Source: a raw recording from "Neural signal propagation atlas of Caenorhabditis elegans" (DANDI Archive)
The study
The authors stimulate single head neurons of immobilized, awake C. elegans one at a time, usually about every 30 s, with a cell-sized two-photon spot while imaging calcium across the head, and compare the responses with the anatomical wiring. Neurons express the nuclear calcium indicator GCaMP6s and the light-activated actuator GUR-3/PRDX-2.

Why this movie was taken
It is a short excerpt of one of many long recordings collected to map signal propagation between neurons; it was not chosen for what it shows. Young adult, wild-type background (AML462). Left: GCaMP fluorescence; small spots are neuronal nuclei, brighter with more calcium; much larger blobs are probably not neurons. Right: dF/F against the first 7 s, orange up, blue down, saturating at ±100%, each frame averaged with the one before. Pulses at 7.3-7.8 s (ring 78% from left, 81% from top of each panel) and 38.1-38.6 s (44%, 36%), both aimed at unidentified neurons. The ring appears 3 s before a pulse and is red during it. About 2 volumes/s, 118 frames, 0-58.51 s; maximum projection, so depth is lost. Movement is uncorrected and gives paired orange and blue edges; a flash only during a pulse can be artefact. No scale; orientation may be rotated or mirrored.

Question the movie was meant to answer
Does calcium change in the targeted neuron or in other neurons after each pulse, and if so where, when and in which direction?

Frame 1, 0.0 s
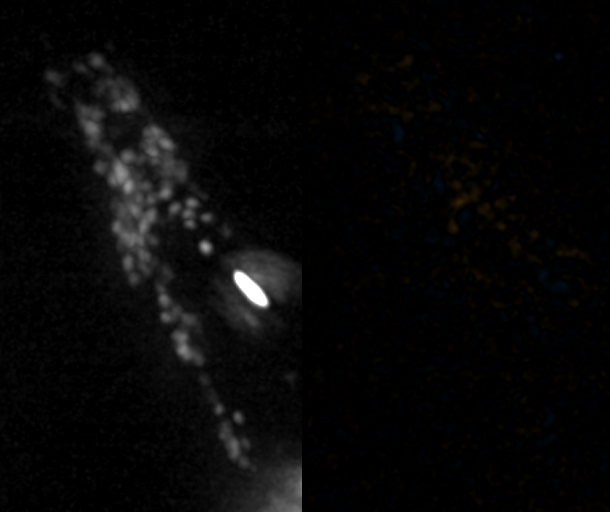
The system is the head nervous system of an awake, immobilized worm. Each small spot is a neuron's nucleus, where GCaMP6s reports calcium that follows the cell's electrical activity, smoothed and slightly delayed relative to the cytoplasm. The nuclei crowd into ganglia, and the darker gaps among them are probably nerve ring neuropil and pharynx, where a nuclear reporter shows nothing. The narrow chain trailing from the main cluster is probably ventral ganglia leading toward the nerve cord. The saturated ellipse and the diffuse glow at the posterior edge are probably not neurons.

Most *C. elegans* neurons signal with graded potentials, through chemical synapses, gap junctions and extrasynaptic neuropeptides. Light acting on GUR-3/PRDX-2 should depolarize one neuron and admit calcium, and its partners may then rise, fall or stay silent. The first target lies by a small nucleus beside the far end of the chain, the second within the crowded main ganglia.

No neuron has been stimulated yet. Nuclei differ in brightness, but expression and depth contribute as well as calcium. Departures from baseline are faint and patchy, with a slight excess of increases among mid-head nuclei; this could be mild spontaneous activity, early bleaching or small movements. The network is near its reference state, as expected because this frame belongs to the baseline.

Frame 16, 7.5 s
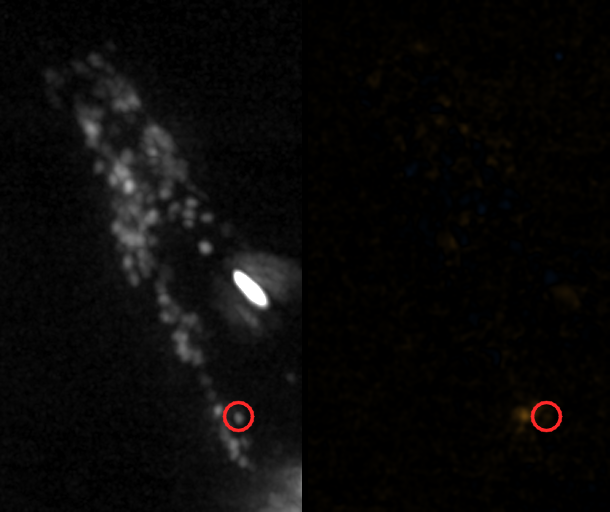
The first stimulus is being delivered, and the earliest signal appears beside the target rather than in it. A compact rise, well below saturation, sits on the neighbouring nucleus at the edge of the chain, while the small nucleus inside the ring is near baseline. The neighbour might be taking in calcium, either because the two-photon spot landed slightly off target and drove its GUR-3/PRDX-2, or because it is coupled to the target. However, the rise has a soft halo and the whole field brightens slightly, so the pulse may simply be adding light. Only a rise that outlasts the pulse would support a calcium response. Nuclear GCaMP6s also lags, so a silent target now does not mean failed activation.

Before the pulse, the network stayed near baseline. The early mid-head increases faded within a few seconds, giving no sign of sustained activity there. The weak changes elsewhere now resemble earlier flicker, so no spread through the network is evident.

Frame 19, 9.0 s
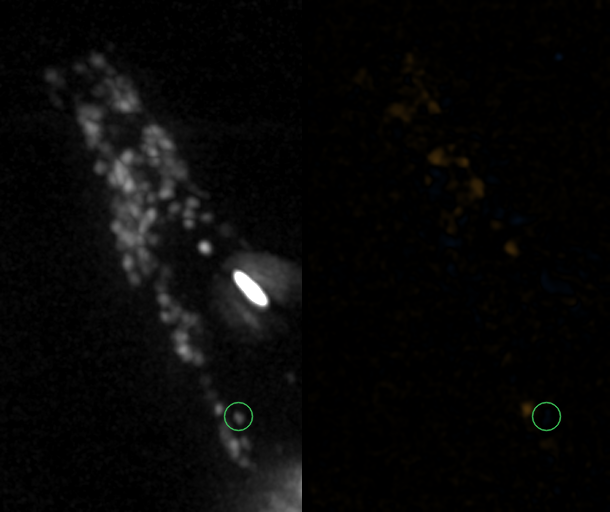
The neuron beside the target probably holds a calcium rise after the light is off. The flared halo faded within about a second of the pulse, as stray light should, leaving a compact increase of about 50% confined to that nucleus. The step is complete at once rather than building up, and it is only about a second old, so it must persist to count as a response. The targeted nucleus stays near baseline, which favours either an off-centre spot that drove the neighbour's GUR-3/PRDX-2 or a target that did not respond.

Farther forward, several mid-head and anterior nuclei and the isolated nucleus near the saturated ellipse now read modestly higher, by about 20-40%, starting just after the pulse. Synaptic or peptide signalling could recruit distant neurons this quickly, but so could a coincident spontaneous change. The ganglia shift sideways by only a few percent of a nucleus's width, so sideways movement explains little of this, although a shift in depth could contribute. These rises are close to each nucleus's own fluctuation, so propagation is possible but not established.

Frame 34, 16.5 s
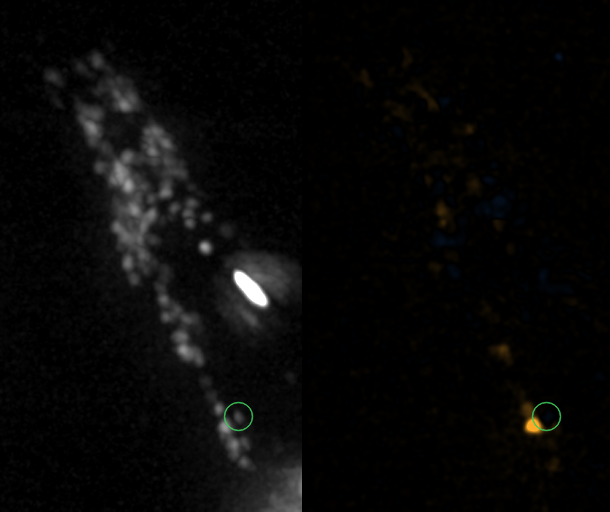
A second neuron in the chain, just behind the first neighbour, is now taking in calcium strongly. Its nucleus begins to rise at about 11.5 s, roughly 4 s after the pulse ended, and by 16.5 s it is nearly four times its baseline brightness and still climbing. The raw image brightens with no matching loss beside it, so movement is an unlikely cause. The first neighbour has kept its increase of about 50% without decline, which strengthens the case for a real response there. Nuclei farther forward in the chain have been slightly raised since about 11.5 s, the endmost chain nucleus is beginning to rise, and the target stays near baseline.

The late onset argues against direct photoactivation with ordinary nuclear GCaMP6s lag. The second neuron may have been slowly depolarized by a partner or a neuropeptide until voltage-gated channels admitted calcium, but one trial cannot exclude spontaneous activity.

Far from this target, one neuron in the main ganglia also joins from about 14.5 s and reads some 40% above baseline. Neurons in two ganglia changing within a few seconds of each other could share an input or belong to one spontaneous network change. The isolated nucleus was back near baseline by 10 s and the mid-head rises faded over several seconds, so my earlier hint of propagation there was at most a brief excursion.

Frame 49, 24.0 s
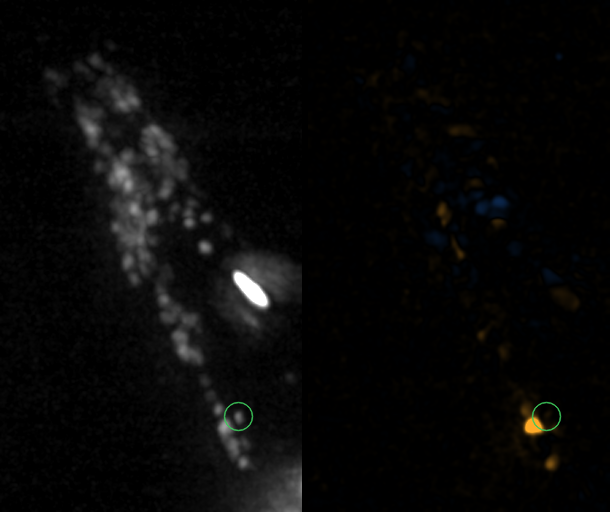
The second neuron is still gaining calcium for several seconds and then levels off: its nucleus climbs from nearly four times baseline at 16.5 s to almost five times at about 21 s, and has slipped only a little by 24 s. A rise lasting some 9 s from onset means calcium entry continued throughout it, probably through a sustained depolarization supported by voltage-gated channels or by continuing input. The first neighbour keeps its steady increase of about 50%, and the target remains near baseline.

A third neuron, at the far end of the chain, joins gradually. Its nucleus climbs from about 30% above baseline to about 70% by 21.5 s and then levels off, brightening in the raw image too. Shared synaptic input, gap junctions or a peptide could recruit it, as could independent spontaneous activity. The neuron in the main ganglia that rose from 14.5 s stays moderately raised, while the modest rise farther forward in the chain weakens.

Three neighbouring mid-head nuclei are falling slowly, by about a third in brightness by 24 s. They dim as separate, still-resolved spots while nuclei beside them hold or brighten, and the ganglia hardly move, so displacement is an unlikely cause. Inhibition or loss of excitatory drive would fit. In immobilized worms, neurons of opposing motor-command states are known to change in opposite directions (PMC7014571), which is another possible reading.

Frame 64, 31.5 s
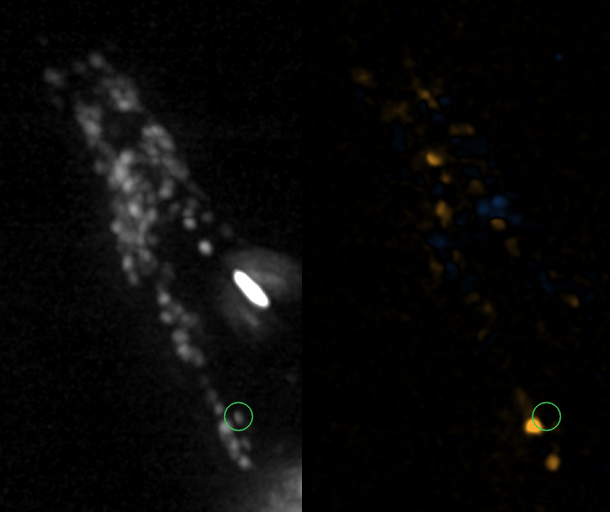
Two chain neurons are keeping calcium raised with no new stimulus, although the stronger one has begun to ease. The second neuron's nucleus holds at a little over four times baseline until about 29 s and then falls to roughly three and a half times by 31.5 s. The third, at the chain's far end, strengthens to about twice its baseline. Slow indicator decay alone would probably not sustain this, so a plateau-like depolarization or continuing synaptic or peptide input is more likely. The first neighbour also keeps its increase until about 29 s and loses nearly half of it by 31.5 s, so the two may share an input that is waning. The target remains near baseline.

In the main ganglia, one anterior nucleus climbs from about 27 s and is brightest now, some 60% above baseline. Two others, including the one raised since 14.5 s, brighten from about 29 s. Starting some 20 s after the pulse, these are more likely spontaneous activity than direct responses. In-plane movement is too small to produce them.

The mid-head trio stays low, by about 40%. The gain along its edge is a separate nucleus just behind, which brightens as the others dim, so neighbouring neurons are changing in opposite directions. The network will not meet the next pulse at its original baseline.

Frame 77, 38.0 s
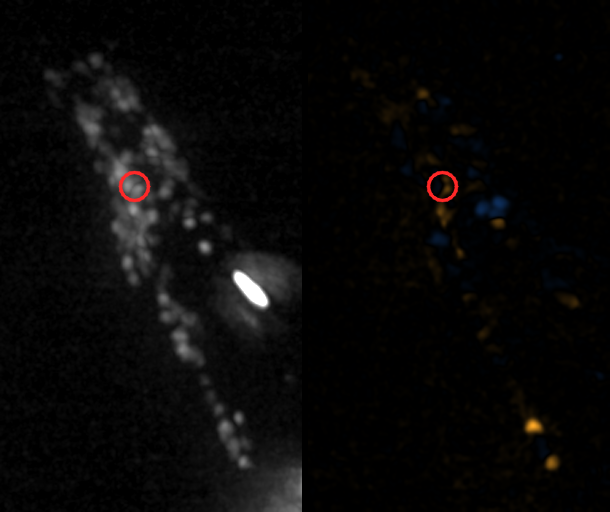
The second stimulus is just starting, and its target in the main ganglia brightens by about a third as the light comes on. So quick a gain on the spot is what stray light would give, and the network's calcium cannot be credited with it unless it outlasts the pulse. A nucleus at the ring's anterior edge was already raised by about 50% from 30.5 s, so that signal does not belong to this pulse either.

Several main-ganglion neurons were relaxing beforehand. The anterior nucleus that brightened around 31.5 s has fallen most of the way to baseline. The one behind the target, strongest near 32.5 s, has declined gradually but is still about 40-50% raised, and it has not returned to rest since it first rose at 14.5 s. Such excursions fit spontaneous activity.

The second chain neuron has eased substantially and has lost more than half of its peak increase, probably as calcium entry weakens. The third holds its rise, and the first neighbour's increase has fallen to about 20%. The mid-head trio stays low and slightly deepens while nuclei beside it brighten, which favours a real calcium decrease, perhaps lasting inhibition or lost excitatory drive.

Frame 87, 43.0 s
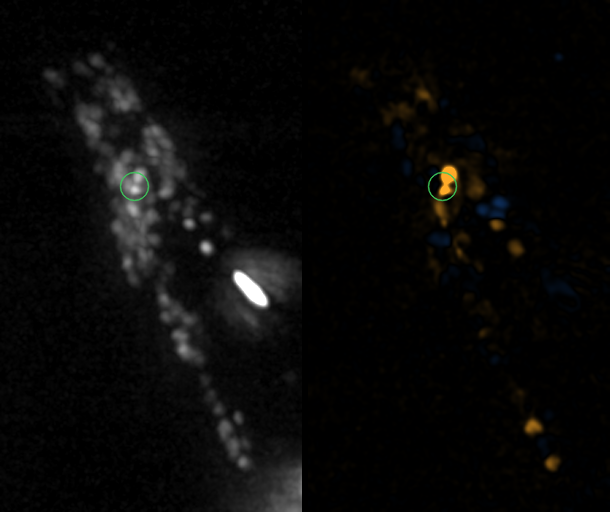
Two adjacent neurons at the second target are now taking in calcium strongly, well after the light went off. The brightening during the pulse is gone by 39 s, as stray light should be, and the target then stays flat until about 41 s. The nucleus at the ring's anterior edge, already mildly raised before the pulse, starts up at 40-40.5 s and is five to six times its original brightness by 42 s. The nucleus inside the ring begins about a second later and reaches its peak, more than twice baseline, near 42.5 s. Both brighten in the raw image without matching losses, and the delay rules out a light artefact.

The abrupt rise after a lag suggests slow GUR-3/PRDX-2 depolarization reaching the threshold for voltage-gated calcium entry, plus nuclear delay. The edge neuron may have been hit directly and recruited the other through a synapse or gap junction, or the spot may have driven both unequally. Its earlier activity leaves a spontaneous upswing possible.

From about 41.5-43 s, a neighbouring mid-head nucleus, one in the rear half of the main ganglia and the isolated nucleus near the ellipse also rise, by about 40%. These widely separated nuclei change together while the head moves little in the plane, so early spread or a shared network change is likelier than movement. The mid-head trio stays low, and both chain neurons remain raised, the second a little weaker.

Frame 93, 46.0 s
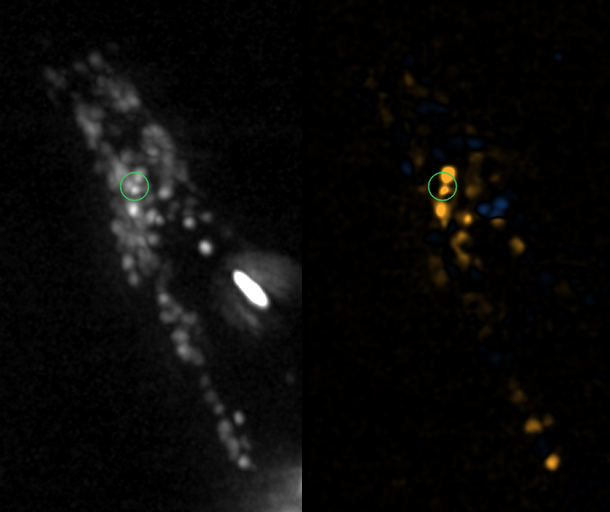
Activity is now widening around the second target. The neuron just behind it climbs from about 50% above baseline at 43 s to more than twice baseline by 46 s, brightening in the raw image without a matching loss. Starting after the first pair, this fits recruitment through a synapse, gap junction or peptide, or slower direct activation by the edge of the spot. However, the same neuron has been moderately raised since 14.5 s, so it was already active and its new surge could also be spontaneous.

The edge neuron is past its peak, though still more than four times its baseline, while the one inside the ring holds its level with little loss.

A small nucleus between the target and the mid-head trio appears from about 44-45 s and is already about two and a half times baseline by 46 s. The neighbouring mid-head nucleus and the isolated nucleus keep rising to about 50-60%, and a nucleus in the rear half of the main ganglia reaches about 80%. Their joint increase after the first pair supports spread or a shared network change, although one trial cannot show which. The mid-head trio stays low, and both chain neurons remain raised, the endmost now gaining again.

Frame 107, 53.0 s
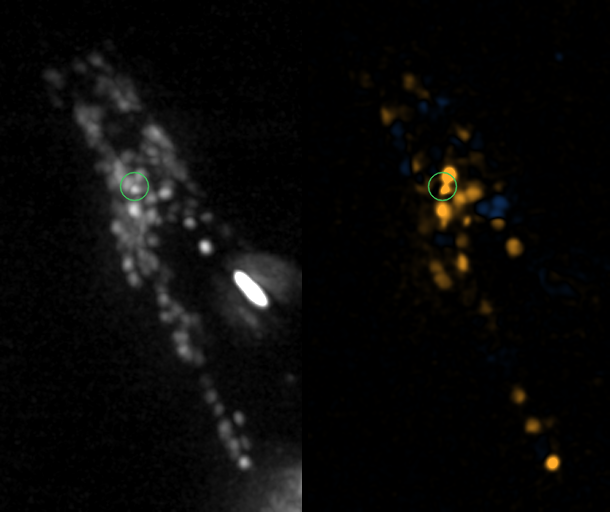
Near the second target, three neurons still hold high calcium, but on different courses. The edge neuron has lost about a third of its peak increase some 11 s after its jump, the one inside the ring is almost unchanged, and the one just behind keeps gaining, to about two and a half times baseline. As in the chain, persistent depolarization is probably prolonging entry, through voltage-gated channels or mutual excitation. C. elegans neurons can respond in a bistable as well as a graded way (PMC10980225). Slow nuclear clearance contributes.

The activity has also reached more distant nuclei. Two neurons at the rear of the main ganglia rise steadily from about 44 and 46-48 s and are now roughly twice baseline. The mid-head nucleus near the low trio stays almost twice baseline, with another beside it joining, and the small nucleus between the target and the trio passes its peak. The isolated nucleus rises by some 70% by 48 s and stays near that level with fluctuations. So many nuclei changing over about 10 s suggests delayed spread from the target area or a wider network transition, rather than movement.

The mid-head trio stays low despite the nearby activity. The chain's endmost neuron climbs to about three times baseline, and one farther forward gains strongly from about 47 s. Their renewed rise follows the main ganglia, but nothing here shows that one caused the other.

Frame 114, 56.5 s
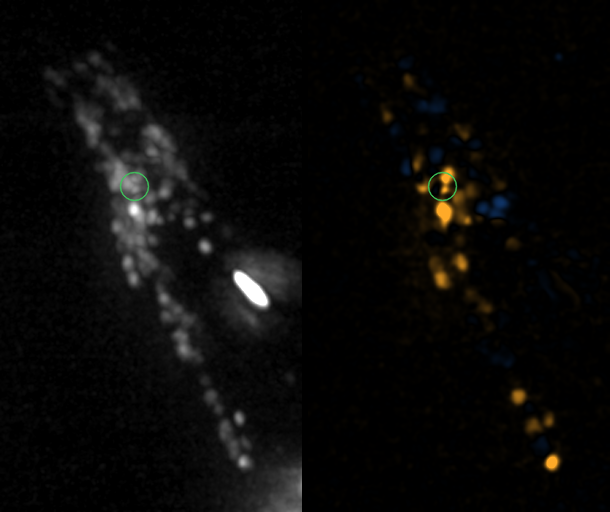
The neurons around the second target are now separating in their activity. The one just behind the ring gains calcium to about two and a half to three times baseline and holds it, becoming the strongest of the group in the raw image, while the edge neuron falls to about three times baseline and the signal inside the ring also shrinks. The first pair is probably relaxing as calcium entry weakens. The later neuron's independent course suggests its own plateau or other input, so it does not simply follow the pair.

The isolated nucleus drops between 53.5 and 55 s, and the mid-head nucleus near the low trio loses about half its increase, while the nucleus beside it stays about twice baseline. The two neurons at the rear of the main ganglia continue to rise, to more than twice baseline, so recruitment is fading in some places and growing in others. The mid-head trio stays low.

In the chain, the endmost neuron remains high and one forward of the first target is climbing quickly. The first target's small nucleus now reads about 50% above baseline, after weaker fluctuations from 46 s. That is nearly 40 s or more after its pulse and too late for a direct response, so ongoing network activity is more likely.

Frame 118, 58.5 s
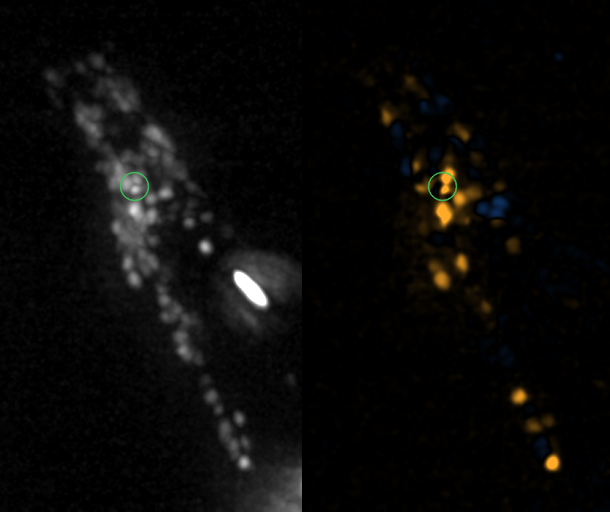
The network ends the recording still in an altered state, with the neurons around the second target on raised calcium about 20 s after its pulse. The edge neuron has come down to about three times baseline, well under half of its peak increase, so it is relaxing slowly. The signal inside the ring recovers somewhat after its dip, so that neuron is fluctuating rather than steadily declining. The neuron just behind dims slightly but stays near two and a half times baseline. Between them and the low mid-head trio, one nucleus sharpens into a clearer rise by 58.5 s, so activity there is intermittent rather than gone.

The two rear neurons of the main ganglia and the endmost chain neuron remain more than twice baseline, and the chain neuron forward of the first target reaches about three times. The mid-head trio is still at about half to 60% of its starting level, while the first target's small rise weakens.

Overall, the second pulse was followed by a delayed, sustained local increase and then by rises in more distant nuclei, plausibly evoked. The first target showed no clear response, its neighbour stepped up with the pulse for about 20 s, and the later chain activity remains only a possible effect. Repeated trials would be needed to separate propagation from spontaneous activity.

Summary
The worm's head neurons signal with graded potentials through synapses, gap junctions and peptides, and nuclear GCaMP6s gives a slowed readout of the resulting calcium. Activity stayed near baseline until the first pulse (7.3-7.8 s). The targeted nucleus did not respond clearly, but its neighbour in the chain stepped up by about 50% with the pulse, held that until about 29 s and then faded. A second chain neuron began rising at about 11.5 s, peaked near 21 s at almost five times baseline, stayed high until about 29 s, and lost more than half of that increase by 38 s. The chain's endmost neuron joined from about 16 s and kept rising in steps to the end. One neuron in the main ganglia rose from 14.5 s, and three mid-head neurons dimmed by about a third by 24 s and stayed low.

The second pulse (38.1-38.6 s) gave a brief brightening at the target that vanished with the light. A nucleus at the ring's anterior edge, mildly active since about 30 s, then rose from 40-40.5 s to five to six times baseline by 42 s. The one inside the ring followed from about 41 s, and the one just behind, already moderately active, climbed strongly between 43 and 46 s. Mid-head, isolated and rear main-ganglion neurons joined over the next 10 s. At 58.5 s the local three remained raised, although the edge neuron was relaxing.

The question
The movie answers partly. After the second pulse, calcium increased in and immediately beside the target, then just behind it, then in more distant nuclei (43.0, 46.0, 53.0 and 58.5 s, against 38.0 s). Nuclei at least 30% above baseline went from about 8 to 15 of 59 measured by 44 s. The delay, persistence and raw brightening argue against a light artefact, and the ganglia moved too little in the plane to explain it, so an evoked response is plausible. Projection and spot size leave unclear which neuron was driven directly, and the edge neuron and the one behind were already active beforehand. After the first pulse, the target showed no clear response. The neighbour's increase is locked to the pulse and outlasts it by some 20 s (9.0-24.0 s), so it is the best candidate for a response. The chain rise (16.5, 24.0 s), the main-ganglion rise and the mid-head decrease follow by several seconds and are only possible effects. One trial per target cannot separate propagation from spontaneous activity or establish connections.

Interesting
1. Two chain neurons keep calcium high for more than 20 s without new stimulation, one easing after about 29 s and the other still growing. This could be intrinsic plateau potentials, since some C. elegans neurons respond in a bistable way (PMC10980225), or continuing input. I am confident of the persistence but not of its cause. Voltage recording, or brief silencing of candidate inputs, could distinguish them.

2. Three mid-head neurons stay low while neurons nearby become active. They may be under lasting inhibition, have lost excitatory drive, or belong to a motor-command state opposed to the active one; such opposed groups are known in immobilized worms (PMC7014571). I am fairly confident of a real decrease, because the nuclei dim in place while one next to them brightens and the typical nucleus shows no bleaching. Tracking in three dimensions against a calcium-insensitive red marker would test it; mutants lacking inhibitory receptors could then test the cause.

3. From about 44 s, two neurons at the rear of the main ganglia climb to more than twice baseline, and a chain neuron forward of the first target follows from about 47 s. They could belong to a slowly spreading or spontaneous network state. I am confident of the rises but unsure of any link to the pulses. Repeated trials, sham pulses and *unc-31* mutants, which are deficient in dense-core vesicle release, could test timing and peptide signalling.

